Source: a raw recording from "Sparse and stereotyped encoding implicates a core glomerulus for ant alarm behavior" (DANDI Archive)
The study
The authors image odour-evoked calcium signals in the antennal lobe of living clonal raider ants (Ooceraea biroi), asking how alarm pheromones are represented across glomeruli and how alike this is between individuals. Stimuli across the collection are alarm pheromones, general odorants and a paraffin oil control.

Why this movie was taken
It is one trial of many, from the unilateral alarm pheromone experiment; it was not chosen for what it shows and may be uneventful. A worker 97-104 days into adulthood received 3% 4-methyl-3-heptanol, an alarm pheromone, from 2.3 to 7.3 s. GCaMP6s in olfactory sensory neuron axons (ObirOrco-QF2, 15xQUAS-GCaMP6s) brightens as calcium rises. Right antennal lobe; up is lateral, right is anterior, though the picture may be rotated or mirrored. Left panel: fluorescence, dim planes brightened. Right panel: largest dF/F among planes against the first two volumes, black 0% or less to white +150%; falls are not shown, and movement or depth drift can cause speckle, patches or bright edges. Maximum projection of 8 of 33 planes (35-140 µm deep, 15 µm apart), so depth is lost. Sideways shifts were corrected per plane; bleaching was not. 40 frames, about 1.2 s apart, 0 to 47.18 s; 0.385 µm per pixel. No glomeruli are labelled.

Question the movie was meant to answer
Does calcium in the sensory axons of the antennal lobe change around the odour pulse, and if so where, when and for how long?

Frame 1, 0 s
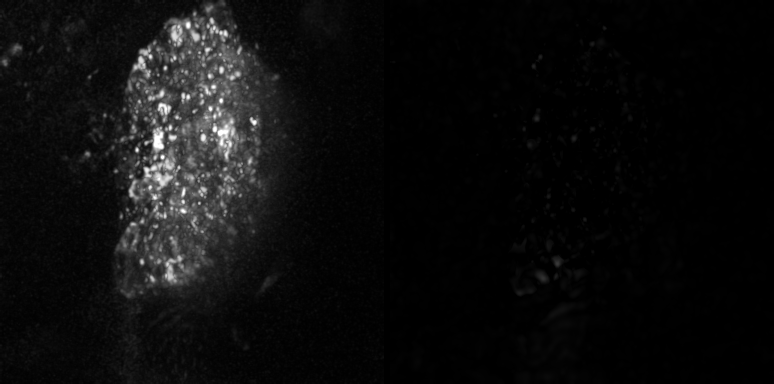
The antennal lobe is the ant's first olfactory relay, where sensory neuron axons from the antenna end in glomeruli, compact knots of neuropil in which they synapse onto projection neurons and local interneurons. In insects generally, neurons expressing the same odorant receptor converge on the same glomerulus, so an odour's identity is carried partly by which glomeruli are active. Odour binding opens receptor-Orco channels in the antenna, spikes travel down the axons, and calcium entering the terminals drives transmitter release. GCaMP6s reports that presynaptic calcium, with a decay slow enough to outlast the spiking. The trial asks which terminals respond to the alarm pheromone 4-methyl-3-heptanol, and for how long.

No odour has arrived yet, and the axons are at rest. Resting GCaMP outlines an elongated lobe packed with bright puncta, probably axon swellings or reporter accumulations, over dimmer neuropil; projecting several depths together blurs the glomerular borders. Change is near zero across most of the lobe, as expected in a volume that helps define the baseline. A few faint patches near one end, medial if the stated orientation holds, mean those spots differ slightly between the first two volumes, through spontaneous activity or small tissue movement.

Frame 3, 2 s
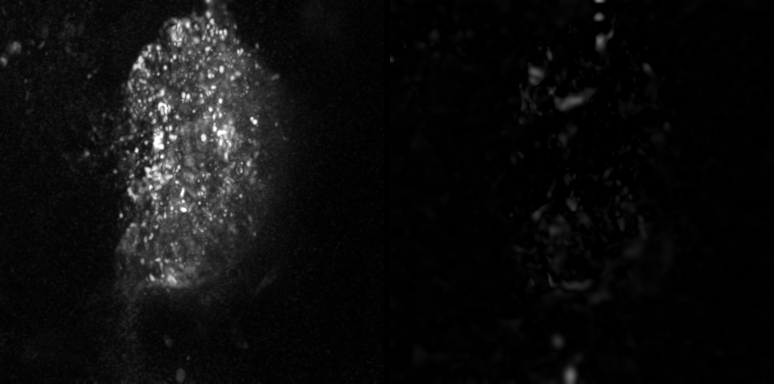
The lobe is shifting in depth as the odour pulse begins, so this first change cannot yet be read as a sensory response. The second volume looks quiet mainly because it forms half of the baseline; the resting anatomy already differs between the first two volumes about as much as between the second and third. The odour therefore need not have started this movement. In the third volume, which falls right at odour onset, many small fragments and curved edges rise together across the lobe, and rises also appear beyond both its ends, where a new spot enters below the medial end. The medial margin also changes shape in the resting image. Calcium entering terminals should instead fill compact glomeruli and leave the anatomy in place. Muscle contraction or haemolymph pumping could produce such movement.

A modest, elongated patch in the lateral part of the lobe is more coherent, and could be the start of a glomerular response. Odour delivery and receptor activation take time, so it needs to persist and strengthen in place to count.

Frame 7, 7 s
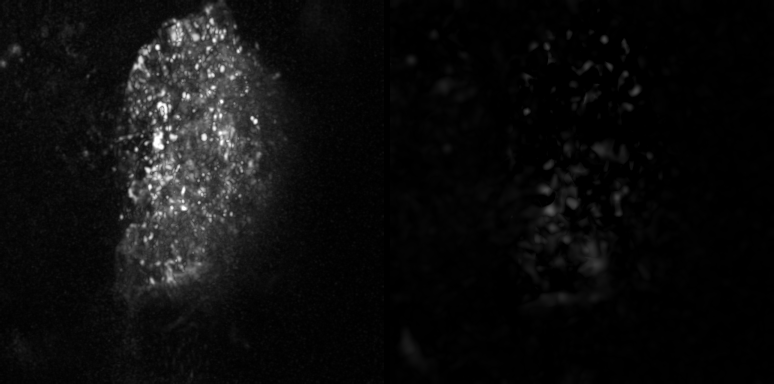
During the odour pulse, the sensory terminals show no strong glomerular response, while the lobe keeps moving. The lateral patch I flagged at 2 s fails its test: it nearly vanishes by 4 s and returns only faintly at 5 s, so it was probably movement.

A better candidate is a small, compact rise nearer the middle of the lobe. It is already faint at 2 s, holds its place through 6 s and is lost by 7 s, just before the odour ends. Calcium entering one glomerulus's terminals could look like this, but it is weak, and a depth change could create or hide it.

The medial half rises repeatedly and is more widely raised by 7 s, but its fragments change shape and position between volumes. The medial border also shows a band of change, and resting puncta are replaced or dimmed, so tissue is probably moving through the imaged planes. A broad, weak calcium rise could be mixed in; persistence after the pulse would not separate it from drift unless it held glomerular shapes.

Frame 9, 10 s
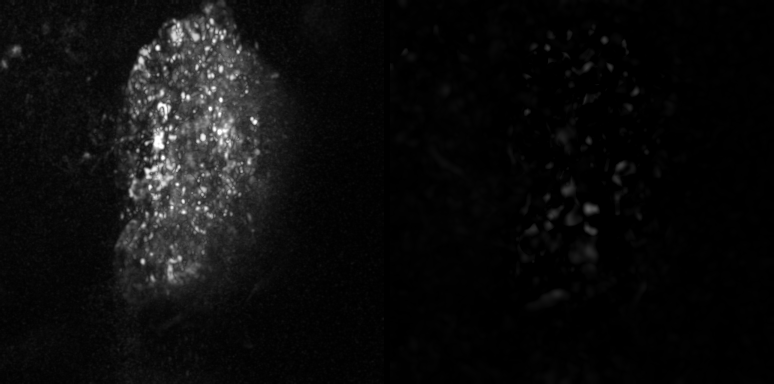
One small group of sensory terminals on the anterior edge may be starting to respond, 1 to 2 s after the pulse. A pair of small spots appears there by 10 s, faint but new, with the first trace of a rise at 8 s. It lies 10 to 13 µm lateral to a short chain of spots that was brighter during the pulse and at 8 s and is fading by 10 s, so the two are different structures. An onset this late does not exclude the odour: in trials of two other workers given the same pheromone, a compact rise on the anterior edge also began only about 5 to 6 s after the pulse started.

Elsewhere the medial half stays raised but fails the shape test. Its broad patches at 7 s become slanting streaks at 8 s and a scatter of separate compact spots by 10 s, while the resting medial border and nearby puncta also change. Slow calcium clearance would fade in place, so this tissue is more likely still moving through the imaged planes.

The weak mid-lobe rise seen during the pulse is back at 8 s in the same place and is fainter and more diffuse by 10 s. Dimming and returning within two volumes suits a depth shift, although a weak, brief response there remains possible. Small lateral spots hold their places, probably puncta left slightly displaced from baseline.

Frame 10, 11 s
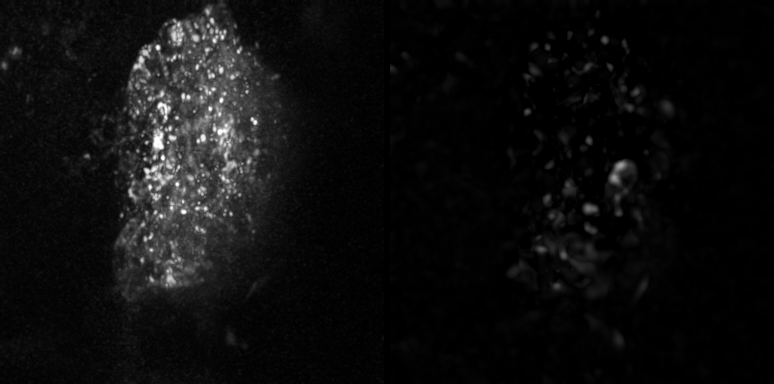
Sensory terminals on the anterior edge now brighten strongly, the first glomerulus-like calcium rise of the trial and probably a delayed response to the pheromone. The faint pair of spots seen at 10 s grows within one volume into a rounded patch roughly 12 to 15 µm across, brightest along one side and dimmer within. Averaged over the patch, the rise jumps from about 10% to 40-45%, and its resting-image fluorescence climbs as well. The puncta and neuropil around it hardly change in the same step, which is among the steadiest of the trial there, so a structure sliding into the plane is an unlikely explanation.

The peak comes about 4 s after the odour ended and 8 to 9 s after it began. Slow odour arrival or clearance could delay it, and in fly sensory axons some glomeruli respond with prolonged or offset time courses (PMC5960692). The same worker also lit a glomerulus within a few micrometres of this place when given the other alarm pheromone, 4-methyl-3-heptanone, beginning near 6 s and peaking near 10 s. One trial cannot exclude spontaneous calcium.

The medial end does move in this volume: its border becomes sharper and changes outline, curved bands replace the soft patch near that end, and a spot appears in the tissue beyond it, much as at 2 s. Those rises remain better explained by displacement.

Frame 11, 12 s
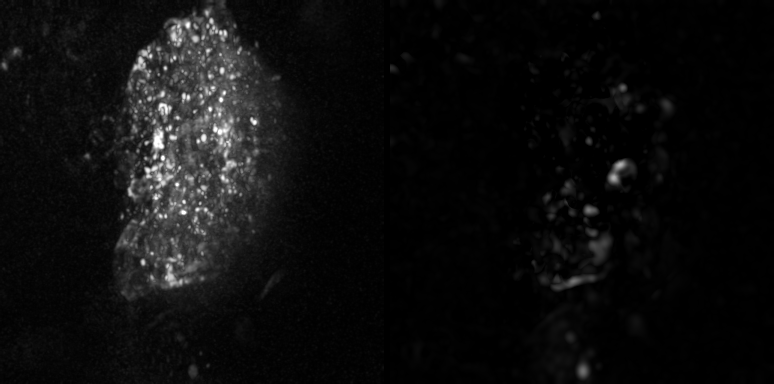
The anterior terminals keep their raised calcium while the medial end of the lobe moves. The patch holds its position and strength in both the change map and the resting image. Its dim interior widens to leave a more open crescent, and the chain of spots below it disappears; small depth changes probably shape this outline, but they do not account for the brightness, which arrived while the surrounding tissue was steady. A second, weaker rise is building in a cluster of spots about 30 µm lateral to the patch, possibly another group of terminals.

The medial end has not settled. A curved band brightens along its border in both the resting image and the change map, as expected when an edge moves into a plane, and a new spot appears beyond the lobe. A soft patch just inside the border is new too, but arrives with this shift. Many small lateral spots fade, so that part has probably moved back toward its baseline position.

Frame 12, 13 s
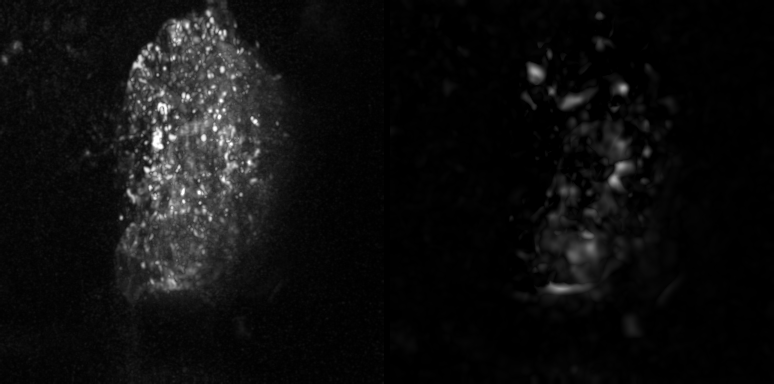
The lobe makes its largest shift so far about 6 s after the odour ended, so the wider rise across it is better explained by tissue changing depth than by renewed calcium entry into the sensory terminals. The resting anatomy is rearranged in the same volume: many puncta disappear or are replaced, smoother neuropil shows through mid-lobe and near the medial end, and the spot beyond that end is lost. New compact and elongated patches appear together in the lateral half, where the tissue had seemed to be settling at 12 s, so that recovery did not last.

The anterior patch comes through this shift with almost the same brightness, which supports sustained calcium there. Its two brightest parts stay in place, but the arc joining them into a crescent is gone, leaving an hourglass; the outline changes with depth while the terminals remain bright. Soft rises in the medial half are broad enough to cover neuropil, but would need to persist once the anatomy returns.

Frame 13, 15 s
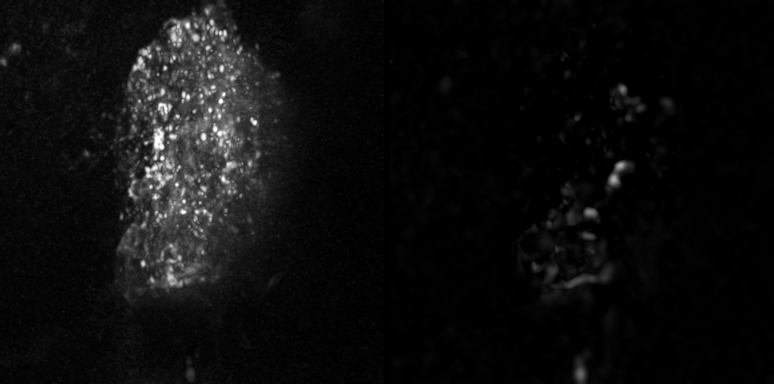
The lobe largely returns from its 13 s shift within one volume, and most of the apparent activity goes with it, but the anterior terminals stay bright. The soft medial rises and lateral patches collapse while many resting puncta reappear and the smooth mid-lobe neuropil recedes. Calcium reported by GCaMP6s would be unlikely to clear so abruptly in step with the anatomy, so those rises were probably movement and the medial ones fail the persistence test.

The anterior hourglass keeps its place, shape and strength through this return. A rise that survives both the shift and its reversal is what sustained calcium in a small group of sensory terminals should look like. The weaker cluster lateral to it also remains raised and could be a second responding group. A spot in the medial half brightens in place, but the nearby border band tilts and a structure appears well beyond the lobe, so that end is still moving.

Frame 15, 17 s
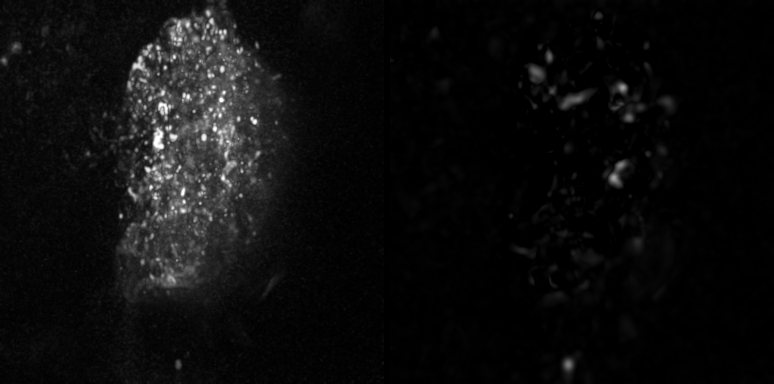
The anterior terminals remain bright about 10 s after the odour ended while the lobe settles for one volume and then shifts again. At 16 s the medial border band and the structure beyond the lobe disappear, and the medial spot that had brightened at 15 s dims, then is lost by 17 s. The resting anatomy around the anterior patch is then close to its state during the pulse, when the patch was dark, so displacement alone does not explain its brightness.

At 17 s puncta give way to smoother neuropil in the medial half, a spot reappears beyond that end, and compact and elongated patches arise together in the lateral half. This resembles the 13 s shift and the one at 2 s, which suggests that the tissue repeatedly revisits a similar displacement, perhaps through muscle contraction or haemolymph pumping, and confirms that the lateral patch seen at 2 s was positional.

The anterior hourglass dims only modestly at 17 s, mainly in its lateral lobe, with a faint arc reappearing on its anterior side. The cluster of spots lateral to it also stays raised.

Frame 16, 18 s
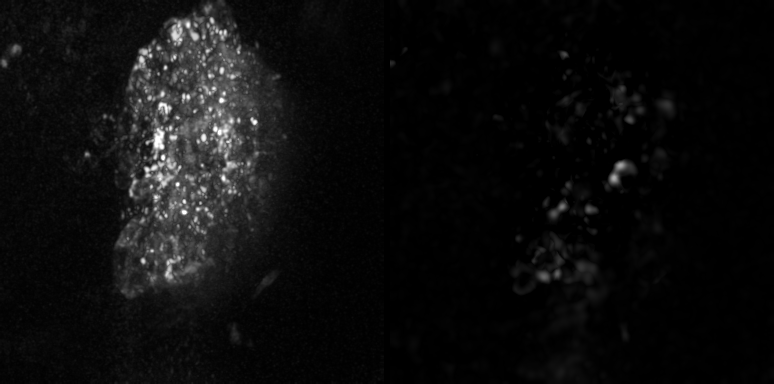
The lobe moves from one displaced position into another about 11 s after the odour ended, while the anterior terminals hold their rise. The lateral patches that arose at 17 s largely collapse within one volume, as they did after the 13 s shift, while rises concentrate in the medial half. There, the resting anatomy is redrawn: the medial border extends and sharpens, puncta change, and the spot beyond that end is lost as a different structure appears. Looped edges along the border fit tissue crossing the imaged planes, so these new rises do not amount to a sensory response. Three compact spots farther into the lobe are more coherent, but they arrive with the shift and must persist to suggest calcium.

The anterior patch regains its crescent as the arc that was faint at 17 s strengthens, while its two bright cores stay in place. Depth probably opens and closes this outline; the brightness of the cores has lasted through every position since 11 s and is better explained by calcium.

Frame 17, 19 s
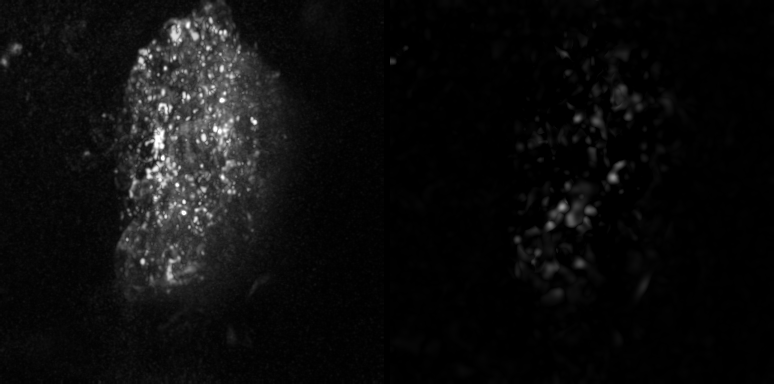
The lobe shifts again about 12 s after the odour ended, and the anterior patch loses part of its outline while its core stays bright. Its arc vanishes and its lateral core shrinks to a thin, dim tail. Calcium would not usually clear from one half of a glomerulus in a single volume, so that part has probably left the imaged plane as the anatomy was redrawn. The steady medial core keeps sustained calcium in those terminals the likelier reading.

The medial border softens and its looped edges break into new fragments, while spots and elongated patches return across the lateral half. A streak appears beyond the lobe beside a structure whose resting signal shifts, showing that tissue outside the labelled glomeruli is moving too.

The three compact spots from 18 s hold their positions, so they pass a first test, though one dims. A softer rise now fills the space between them; a local calcium increase is possible, but it arrives with the movement.

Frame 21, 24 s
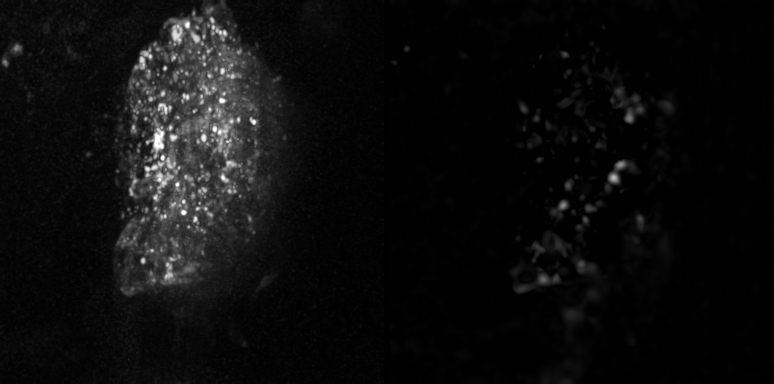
The anterior terminals stay bright up to 17 s after the odour ended, while the lobe keeps moving between a few recurring positions that govern most other rises. At 23 s the resting anatomy and the change pattern closely resemble 19 s. By 24 s the medial border is redrawn, extended and sharpened much as at 18 s, with looped edges and new signal beyond that end.

The anterior arc returns at 21 and 22 s, vanishes at 23 s and returns at 24 s, so depth probably governs it. Its medial core stays bright in every volume, peaking at 22 s, so it does not follow those positions. Averaged over the whole patch, the rise has begun to decline from its level at 11 to 18 s, as expected of a long calcium response that is slowly clearing.

The soft rise between the three compact spots weakens, recovers at 23 s with much the same outline as at 19 s and is largely gone at 24 s, so it is probably positional. A glomerulus-sized patch appears on the anteromedial side at 21 s and dims to a small remnant. A brief spontaneous burst is possible, but it arrives with movement beyond the lobe.

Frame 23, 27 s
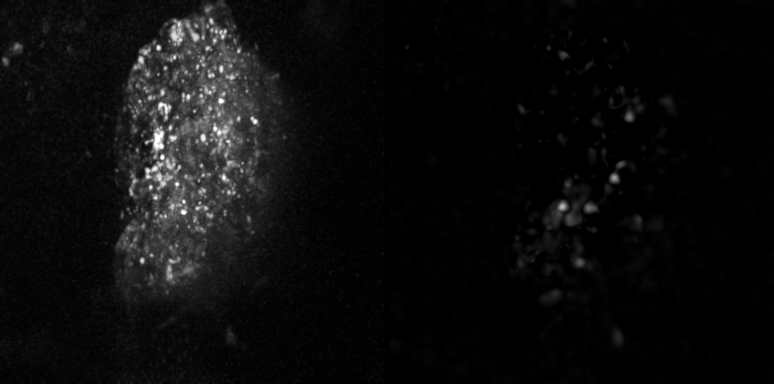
The lobe holds nearly the same position for one volume, then shifts again about 19 s after the odour ended; the anterior core is still bright through both. Its arc shrinks to a short hook at 25 s although the medial anatomy barely changes. Local displacement could do this, and so could calcium beginning to clear from the weaker part of the patch, since the whole-patch rise is now less than half its 11 to 13 s level at 27 s.

At 25 s the medial border stays sharp while its looped edges fade. By 27 s that border blurs, and a structure beyond the lobe brightens in the resting image as new spots appear there.

The soft rise between the compact mid-lobe spots returns in that same volume, split into several rounded parts. It could be weak calcium in neighbouring glomeruli, but it has now recurred with a softened medial border at 19, 23 and 27 s, so displacement explains it better.

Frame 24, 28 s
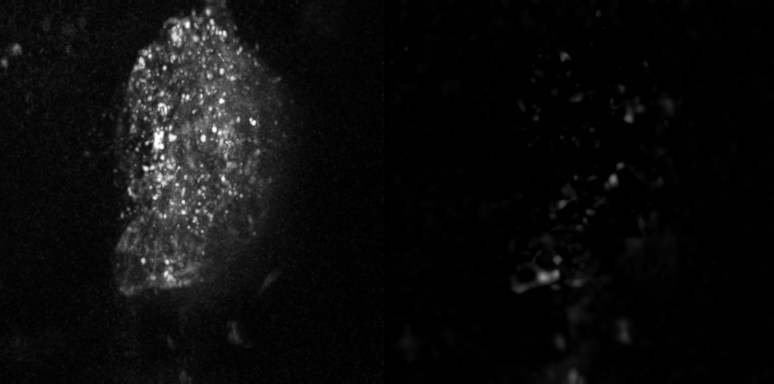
The lobe swings back toward its sharp-bordered position about 21 s after the odour ended, and the mid-lobe rises do not survive the move. The soft rounded parts collapse within one volume and the compact bright spots among them dim sharply. GCaMP6s in active terminals should fade more slowly and in place, so I read this loss as mainly positional.

At the medial end, the border extends and sharpens in the resting image. A ring roughly glomerular in size appears there, bright along its border side and dark within. It could be a glomerulus with active terminals at its rim, but it arrives with the redrawn border, so its edge has more likely entered an imaged plane. Several structures also appear or brighten beyond the lobe, as expected if surrounding tissue moved too.

The anterior core stays in place but dims, and its hook is reduced to a small separate spot. Slow decay of the calcium rise that began near 9 to 11 s would give this, with some help from the shift.

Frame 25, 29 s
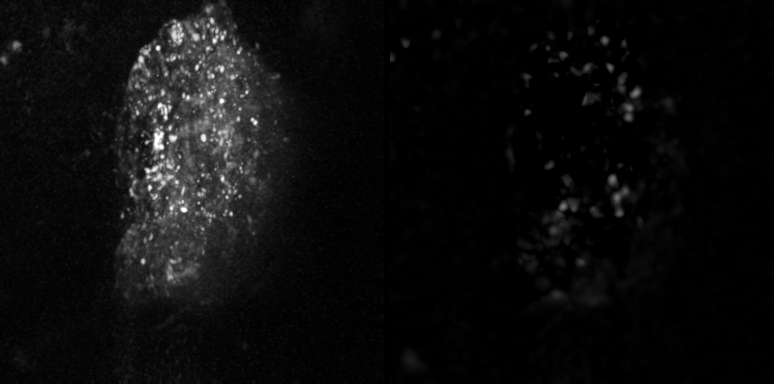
The lobe leaves its sharp-bordered position within one volume, about 22 s after the odour ended, and the ring at the medial end goes with it. That supports my 28 s reading that an anatomical edge had entered an imaged plane, because GCaMP6s in active terminals should have faded more slowly and in place. In the resting image the medial border blurs and the structures beyond it disappear, while small patches return across the lateral half, much as after the 13 s shift.

Soft, fragmented rises reappear between mid-lobe and the medial end, again with a softened border, so displacement explains them better than renewed calcium entry.

The anterior core keeps its place and roughly its strength, so the dimming at 28 s is not continuing as a clear decay. A short chain of spots appears just medial to it, where nothing comparable stood a volume earlier. Neighbouring terminals could be active, but the chain arrives with the shift and would need to outlast it.

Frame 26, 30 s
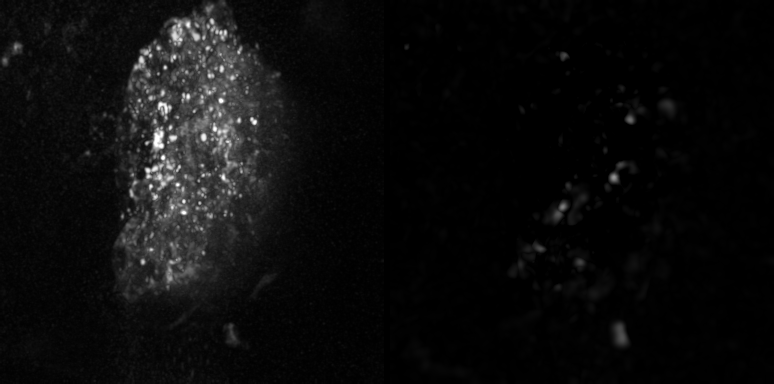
The lobe shifts again about 23 s after the odour ended, and most of the small rises from 29 s collapse within one volume, too abruptly and too widely for calcium clearing from the sensory terminals. The lateral patches nearly vanish, while the resting puncta and medial outline are redrawn. A compact structure and thin streaks appear in the tissue beyond the medial end, showing that the surroundings move with the lobe.

The chain medial to the anterior core disappears, so it fails the persistence test and was probably positional. The core itself stays bright in place and regains a hook on its anterior side, another sign that its outline depends on depth. The cluster lateral to it, steady earlier, is reduced to essentially one spot.

One compact mid-lobe spot also holds its position, flanked by a soft band absent a volume earlier. The band repeats the outline of the soft rise seen there at 19, 23 and 27 s, so it is one structure that comes and goes with position rather than a new event, although weak calcium in it is not excluded.

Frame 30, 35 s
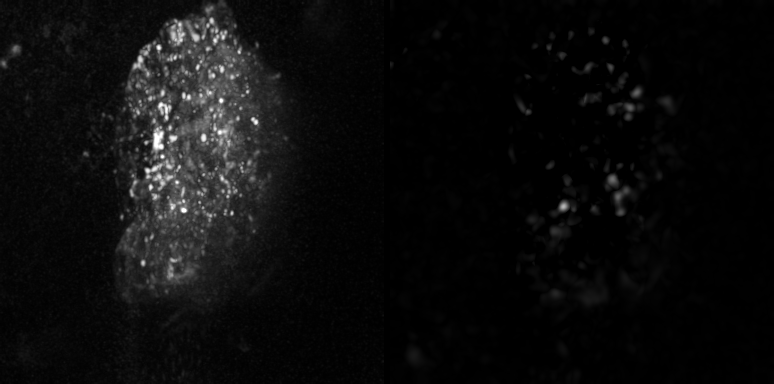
The anterior terminals keep a reduced rise 24 to 28 s after the odour ended, while the lobe passes through further displaced positions. The core persists in every volume at roughly half its earlier strength as its hook shrinks and disappears, which fits a slow decay better than a fixed displacement.

Other rises follow the movement. They spread through the medial half at 31 s, break into differently shaped fragments at 33 s and largely collapse at 34 s, too quickly and with too much rearrangement for GCaMP6s decay in place. At 35 s the medial resting anatomy is redrawn and patches return across the lateral half, as at 29 s. The chain medial to the anterior core returns with them, which supports my view that it is positional.

One compact mid-lobe spot also survives every volume, brightest at 33 s. At only about 4 µm across it is probably a single axon swelling rather than a glomerulus; local calcium or a lasting displacement could explain it. The soft band beside it shows again at 33 s in the same outline.

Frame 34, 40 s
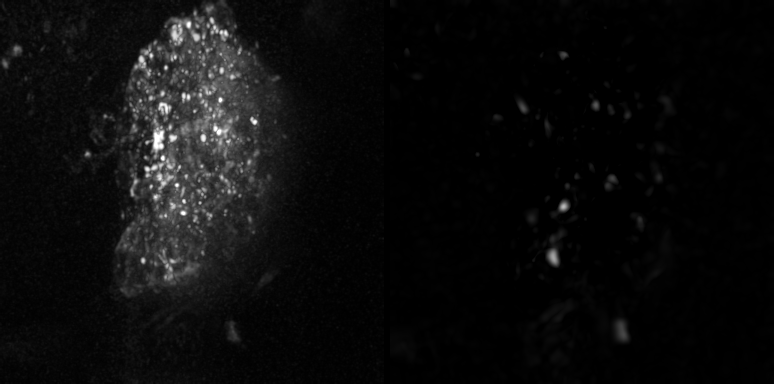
The anterior rise is fading out by 33 s after the odour ended. The core is still clear at 36 s, then dims stepwise, and by 40 s it is weak and split by a dark cleft while the resting-image fluorescence of the patch has returned to about its pre-odour level. A slow calcium decay over roughly 30 s explains this return; the cleft itself may be a depth effect.

The lobe keeps moving. The lateral patches and the chain medial to the anterior core collapse by 36 s, as two structures appear in the tissue beyond the medial end and remain to 40 s. Soft rounded rises gather between mid-lobe and the medial end at 39 s, then mostly vanish within one volume, so they fit displacement rather than terminals clearing calcium.

At 40 s a compact patch of about 4 by 6 µm brightens abruptly near the medial end. A spontaneous burst is possible, but a branched structure sharpens there in the resting image and the border extends, so movement is likelier. An elongated punctum on the posterior margin of the lateral half, first clear at 34 to 36 s, also stays bright; at about 3 by 5 µm it is probably a displaced axon swelling. The mid-lobe spot persists, dimming at 38 s and recovering.

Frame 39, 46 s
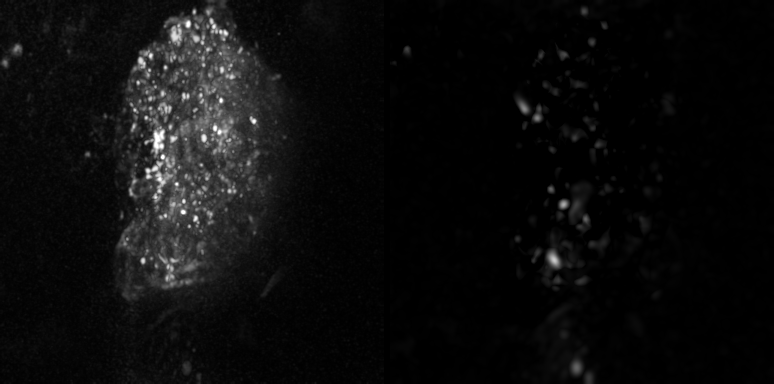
The anterior terminals are now back at rest: the long-lived core shrinks into faint remnants and the patch's fluorescence falls to or slightly below its starting level, as expected at the end of a slow calcium decay, with some contribution from depth drift.

The soft band beside the mid-lobe spot, about 10 by 20 µm and plausible for glomerular neuropil, is visible from 41 s through 46 s while structures beyond the lobe come and go. It is not new. The same outline appeared in volumes scattered from 19 to 39 s whenever the lobe took suitable positions, so it more likely reports slow drift holding that tissue in an imaged plane than a late spontaneous burst, though weak calcium cannot be excluded. A second soft rise toward the medial end builds from 42 s and breaks up at 46 s as the border is redrawn and lateral fragments return, so it is probably positional.

The medial patch I called a possible brief burst at 40 s lasts throughout, dimming at 44 and 45 s and recovering, which makes a single burst unlikely. The mid-lobe spot and the elongated punctum on the posterior margin also persist. None of these is timed to the odour.

